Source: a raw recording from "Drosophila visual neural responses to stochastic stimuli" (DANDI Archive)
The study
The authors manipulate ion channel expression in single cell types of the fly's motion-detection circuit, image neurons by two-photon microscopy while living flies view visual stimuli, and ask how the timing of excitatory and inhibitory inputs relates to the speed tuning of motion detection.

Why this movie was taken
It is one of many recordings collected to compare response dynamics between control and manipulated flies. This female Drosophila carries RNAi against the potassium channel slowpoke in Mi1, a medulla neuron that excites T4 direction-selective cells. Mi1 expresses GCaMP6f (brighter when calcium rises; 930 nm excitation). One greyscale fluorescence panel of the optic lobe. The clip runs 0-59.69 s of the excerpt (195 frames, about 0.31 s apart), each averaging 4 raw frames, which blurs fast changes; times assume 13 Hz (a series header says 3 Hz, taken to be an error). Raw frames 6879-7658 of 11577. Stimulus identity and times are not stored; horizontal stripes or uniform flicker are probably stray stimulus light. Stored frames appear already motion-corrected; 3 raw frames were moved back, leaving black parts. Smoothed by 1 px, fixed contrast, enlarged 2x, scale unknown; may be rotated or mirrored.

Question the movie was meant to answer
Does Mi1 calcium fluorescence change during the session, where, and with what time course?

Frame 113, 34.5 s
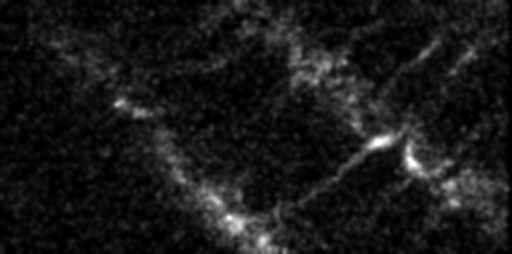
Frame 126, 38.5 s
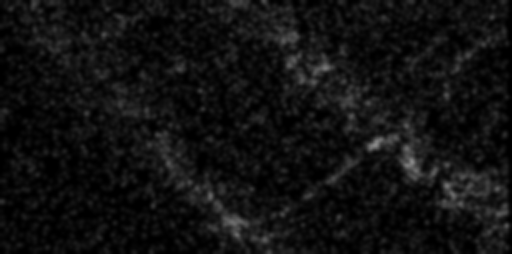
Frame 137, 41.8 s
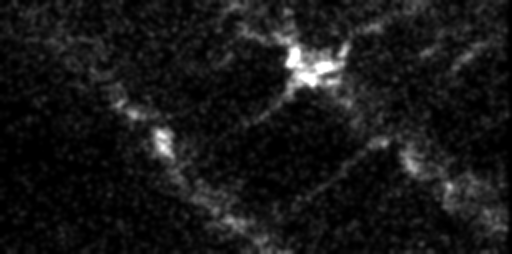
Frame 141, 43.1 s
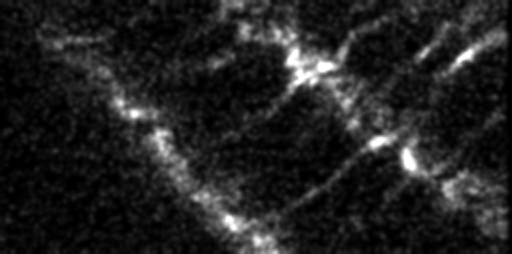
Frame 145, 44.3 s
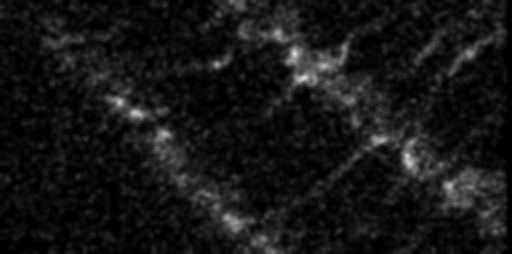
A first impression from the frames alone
One Mi1 cell raises calcium strongly through both layers while its neighbours stay low. Seen: from about 40.0 s one arbor brightens at least six-fold, with an outer neurite, a process entering the gap and one patch in the opposite band, while other columns stay near their low state. It stays high until about 43.7 s, when shared activity has joined in, and is faint by 45.5 s. Focus shift or stray light should not select matched parts of one column. Known: Mi1 is columnar with a small receptive field, and slowpoke helps repolarise membranes. Inference: a local stimulus, spontaneous activity, or a calcium plateau in a cell with especially strong slowpoke knockdown could each explain it. The roughly 1 s climb and 3-4 s duration exceed GCaMP6f kinetics alone, so input or depolarisation was prolonged.

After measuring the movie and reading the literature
One fly visual neuron lights up alone, briefly
Once in a one-minute recording from one fly, what looks like a single columnar visual neuron became about six times brighter in both visible layers for two to four seconds while its neighbours stayed quiet; the stimulus record is missing, so the cause is unknown.

What would decide the cause could not be tested: there is no stimulus log, no dark recording and no large set of flies. What follows is one event in one column of one fly.

Mi1 neurons each serve one column of the fly's visual map, with arbors in several medulla layers. In this clip the columns mostly brighten together. At 39.4-40.9 s a branched arbor, its outer neurite, a process entering the gap and a patch in the opposite band rise together, to 5.6 and 6.1 times their level just before, or 4.4 and 4.7 times a longer baseline. Saturation makes these lower bounds. The excess reaches 20-22 robust SD, while 0 of 8 comparison regions exceeds 3.2.

Arbor and patch probably belong to one cell: their leftover fluctuations outside the event correlate at 0.70, against at most 0.22 for the arbor with any other region. Layer names and the Mi1 identity are inferred. Motion and focus do not explain it: the shift is at most 1.6 px and texture is unchanged. Averaging and excerpting could not create the isolated column, but they can smooth several brief responses into one slow climb and hide repeats outside the clip.

The duration needs trimming. The local excess lasts 2.2-2.5 s at half height; the longer raw plateau includes the next shared transient.

Is it unusual? Smaller events matched in both bands occur in the control and in one other slowpoke-RNAi fly, the two movies where this was tested. The sustained excess here, 3.5 column medians, is the largest, against 1.2 in the control, 1.06 and 1.27 in the other slowpoke-RNAi flies, 1.8 with nAChR RNAi and 2.5 with NaChBac. Brief NaChBac peaks are higher, 5.4 against 4.3. As the two other slowpoke-RNAi flies resemble the control, nothing links the event to the knockdown.

My leading guess, at 0.45, is local visual input. In the control and both other slowpoke-RNAi flies local activity alternates on a 10-s cycle, as a patterned stimulus would cause. Evidence against it is serious: this fly lacks that local cycle, and the event does not recur at the 10.2-s rhythm. Spontaneous depolarisation (0.33) is nearly as good, and a slowpoke-related plateau (0.17) remains possible.

The nearest paper opened, PMC13211874, already shows sustained Mi1 responses to light and single-cell receptive fields. What is left is one unaveraged solitary event of unknown trigger. The source paper itself could not be opened. Aligning all 11577 raw frames to the stimulus log would settle most of it.

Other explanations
1. Spontaneous single-cell depolarisation unrelated to the knockdown (about 0.33). For: solitary, no local stimulus rhythm in this fly, begins about 2.5-3 s before the shared transient. Against: nothing direct; darkness not recorded.
2. Plateau or altered excitability from slowpoke RNAi (about 0.17). For: genotype, amplitude, slow rise. Against: the 2 other slo-RNAi flies reach 1.06 and 1.27, like the control's 1.2; 1 of 3 slo flies, 1 event; this cell otherwise responds with its neighbours; knockdown per cell unmeasured.
3. Damage or dying cell (about 0.03). Against: near baseline by frames 149-151, later activity normal.
4. Focus, motion, stray light or processing (about 0.02). Against; dips at 136 and 138 may be focus or stimulus flicker.

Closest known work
Nearest: PMC13211874 (passages opened): GCaMP6f two-photon imaging of Mi1; full-field light gives a transient then a sustained plateau; receptive fields mapped from single-cell ROIs; silencing C2 enhances the peak. Same: cell, indicator, prolonged signal. Different: averaged evoked responses, no slowpoke RNAi. Left as new: only one unaveraged event in which one column acts alone, cause unknown.
PMC8891015 (passages opened): voltage receptive fields of Mi1; no isolated event in the passages read.
PMC6079023 (passages opened): Mi1 calcium under optogenetic inhibition; opposite sign.
PMC13643278 (passages opened): T4/T5 channels; no slowpoke in Mi1 in the passages returned.
PMC9474608: source paper, not opened.

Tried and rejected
Rejected: motion or focus (jump 177-178 detected as positive control); a new plane coming into view; chance pairing of arbor and patch; a local stimulus repeating every 10.2 s within this clip; a travelling wave (fixed position); a general slo-RNAi effect of this size.
Withdrawn from my first version: that all 5 other movies show column-restricted activity of the same sort; band matching was tested in only 2.
Undecided: local stimulus, spontaneous, knockdown.
Limits: averaging of 4 raw frames blurs onset and any fast bursts, so the slow climb could be several brief responses; saturation clips the peak; one optical plane, so deeper neighbours are unseen; 60 s of about 890 s, so repeats outside the excerpt are unknown; if the 3 Hz header were right all times would be about 4.3 times longer; one control fly, with image jumps. Two last searches were refused.

